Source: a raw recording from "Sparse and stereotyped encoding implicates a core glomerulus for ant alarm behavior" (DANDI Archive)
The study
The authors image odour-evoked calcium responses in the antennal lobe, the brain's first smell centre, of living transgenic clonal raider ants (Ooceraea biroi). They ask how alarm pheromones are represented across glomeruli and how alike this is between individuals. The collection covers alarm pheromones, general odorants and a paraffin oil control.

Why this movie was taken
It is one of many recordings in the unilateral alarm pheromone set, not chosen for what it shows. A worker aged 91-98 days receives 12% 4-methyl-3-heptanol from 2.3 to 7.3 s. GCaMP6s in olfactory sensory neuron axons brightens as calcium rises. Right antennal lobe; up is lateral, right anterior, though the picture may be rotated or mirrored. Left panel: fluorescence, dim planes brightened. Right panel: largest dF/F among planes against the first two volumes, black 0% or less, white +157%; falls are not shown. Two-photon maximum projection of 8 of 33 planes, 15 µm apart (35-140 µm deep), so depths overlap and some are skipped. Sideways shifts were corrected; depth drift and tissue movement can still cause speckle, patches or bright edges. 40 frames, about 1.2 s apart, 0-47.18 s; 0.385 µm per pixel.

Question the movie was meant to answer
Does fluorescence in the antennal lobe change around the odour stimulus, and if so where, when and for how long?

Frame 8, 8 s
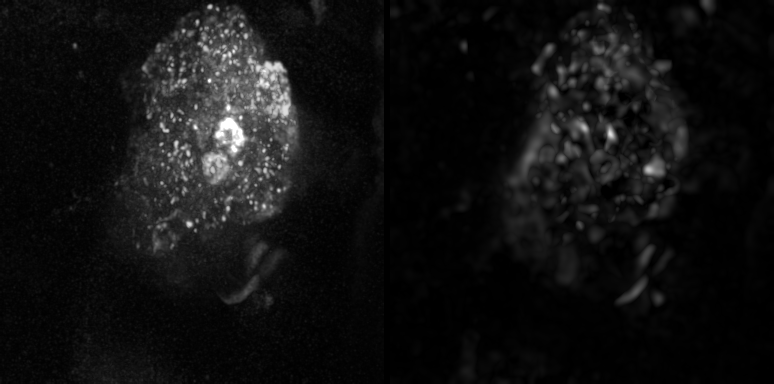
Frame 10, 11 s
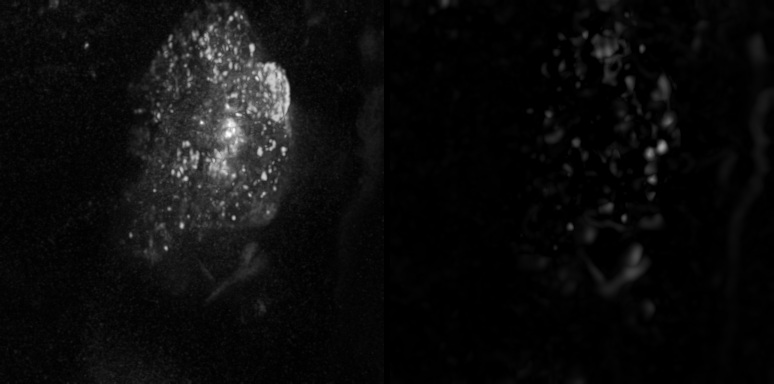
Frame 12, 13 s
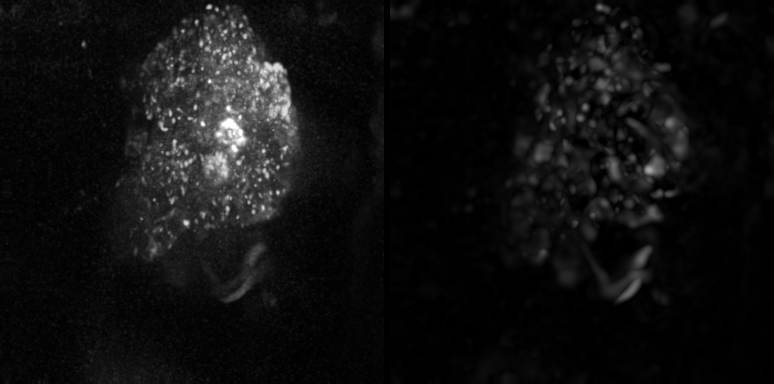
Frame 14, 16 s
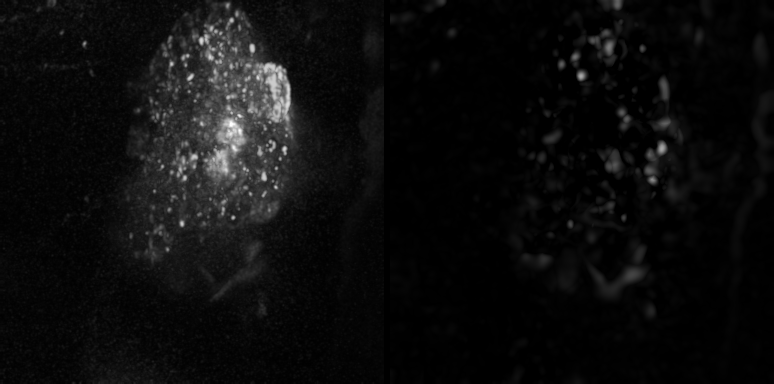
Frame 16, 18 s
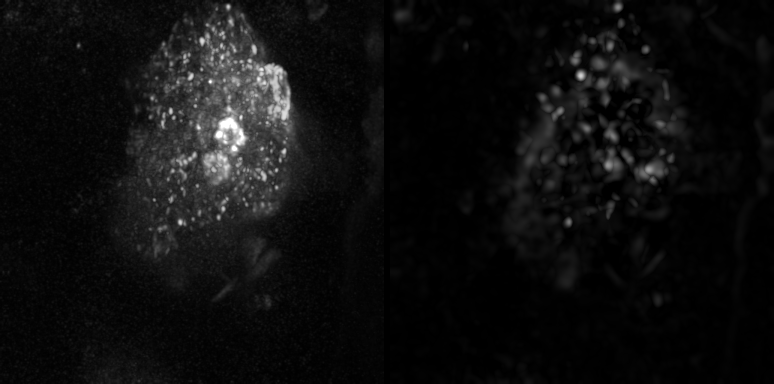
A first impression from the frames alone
One compact site rises after the odour and stays raised across several tissue positions. Seen: the site becomes bright at 8.5 and 9.7 s, reappears at 12.1 s while the lobule is still sharply bounded, and remains at 13.3-14.5, 20.6-24.2 and 27.8 s. It is not comparably raised at 0 or 4.8 s in similar anatomy. My notes put the matched-position excess at about 20-30%. Known: few of about 500 glomeruli answer alarm pheromones in this species (PMC11265976). Inference: it is probably a responding glomerulus. Its onset about 5-6 s after valve opening is late, and its signal outlasts the 5 s odour by 20 s or so.

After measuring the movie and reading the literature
One ant smell-centre spot brightens after alarm odour
In a moving ant brain, one small spot brightens after an alarm odour and did so in both of the two trials of that odour examined in this ant, probably the ordinary sparse response already described for this species; without a blank-air trial, the odour is not proven to be the cause.

Two decisive tests could not be run: no paraffin oil movie was offered, and only a projection of 8 of 33 planes is available. So it is untested whether odour rather than airflow is the cause, and depth movement is not excluded.

An ant's antennal lobe holds about 500 glomeruli, of which few answer alarm pheromone (PMC11265976). The first reader thought one could be seen through a badly moving recording. The brightening is there. The lobe rocks between two positions; within frames 8-24, 10 of 10 frames in one position and 5 of 5 in the other exceed every pre-rise frame of the same position. It is the largest rise in the lobe in both, and in the first position the true before/after split is the best of 35. Raw fluorescence changes less: about 30% at the core, 12-16% against the surround.

Some results went against this. In the second position the site is the lobe maximum in only 6 of 16 frame pairs, and sham comparisons among late frames give a lobe maximum as large in 4.75% of draws. Frame 4 is already at 55%. A wide raw ROI barely changes. The baseline mixes two positions, and the projection can turn movement in depth into brightness.

The best support is the repeat: 1 of 1 further heptanol trial of this ant. Local alignment of the anatomy maps the site to (254,187), already found as the second-strongest response there. Raw signal rises 21%, matched by 1.2% of random sites. Whole-lobe alignment is poorer and points elsewhere. The one hexanol trial of this ant shows nothing distinctive at the mapped place, and three other ants could not be matched.

The late start is common: 17 of 25 top sites in the five other movies reach half-height at frames 7-9. The laboratory's methods include a 3 s delay, a baseline of frames 1-5 and a peak at frames 9-14. Delivery is the likely cause (inference). The long tail is doubtful as a property of this site: raw signal is gone by frame 21 in the repeat but stays up in the main movie, as depth drift would also give.

The likeliest account, about 75%, is an ordinary alarm-responsive glomerulus; depth movement is the main rival, about 20%. The source paper could not be opened, but its follow-up describes such responses and treats this timing as normal. Nothing new is shown.

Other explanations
1. Depth movement or deformation seen through a maximum projection of 8 of 33 planes; about 20% for the rise, and more for the late part. For: bright patches elsewhere follow position ((255,112) in frames 17, 22, 23, 27); 4.75% of sham contrasts are as large; main raw signal does not return while the repeat's does by frame 21. Against: rise within both positions, best of 35 splits, repeat at the registered place.
2. Response to airflow or valve, not odour; about 5%. Untested: no paraffin movie. Against: the laboratory's protocol begins with a paraffin trial requiring constant baseline (methods of the follow-up paper).
3. A specially late or specially prolonged glomerulus; about 3%. Against: 17 of 25 sites elsewhere share frames 7-9, and the last half-height frame elsewhere is commonly 16-36. In the repeat, raw signal at this site lasts only to about frame 20.

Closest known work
PMC11265976 (opened) is nearest. Same: species, GCaMP6s in OSNs, laboratory, odour; a small fraction of about 500 glomeruli respond; six named glomeruli (PGb, PGa, G1-G4); baseline frames 1-5 'before calcium responses were typically detected', peak frames 9-14, area to frame 40. Differs: 48% odour in the plots, other ages besides the earlier 90-day data; this site cannot be assigned to a named glomerulus. Left as new: nothing shown.
PMC9941220 (abstract only): identifies the alarm pheromone, no imaging.
PMC5960692 (abstract only): odour-specific post-stimulus calcium in Drosophila ORN axons, a precedent for signal outlasting odour; different insect.
PMC13733831 (opened, short text, no match for alarm terms).

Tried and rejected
Fixed ROI without position matching: motion dominates. Wide left-panel ROI at (264,168): +3% only. Whole-lobe registration to the repeat: poorer (corr 0.54 against 0.61-0.68 for local templates), gives another place. Hexanol trial at the mapped place: 22% of lobe positions do as well, so no claim. Pairwise lobe-maximum test in position B: 6 of 16, weak. Repeat frames 16 and 20 are gross motion frames. 'Outlasts the odour by 20 s' as a property of this site: dropped, since main and repeat disagree in raw fluorescence. Source paper: not openable.

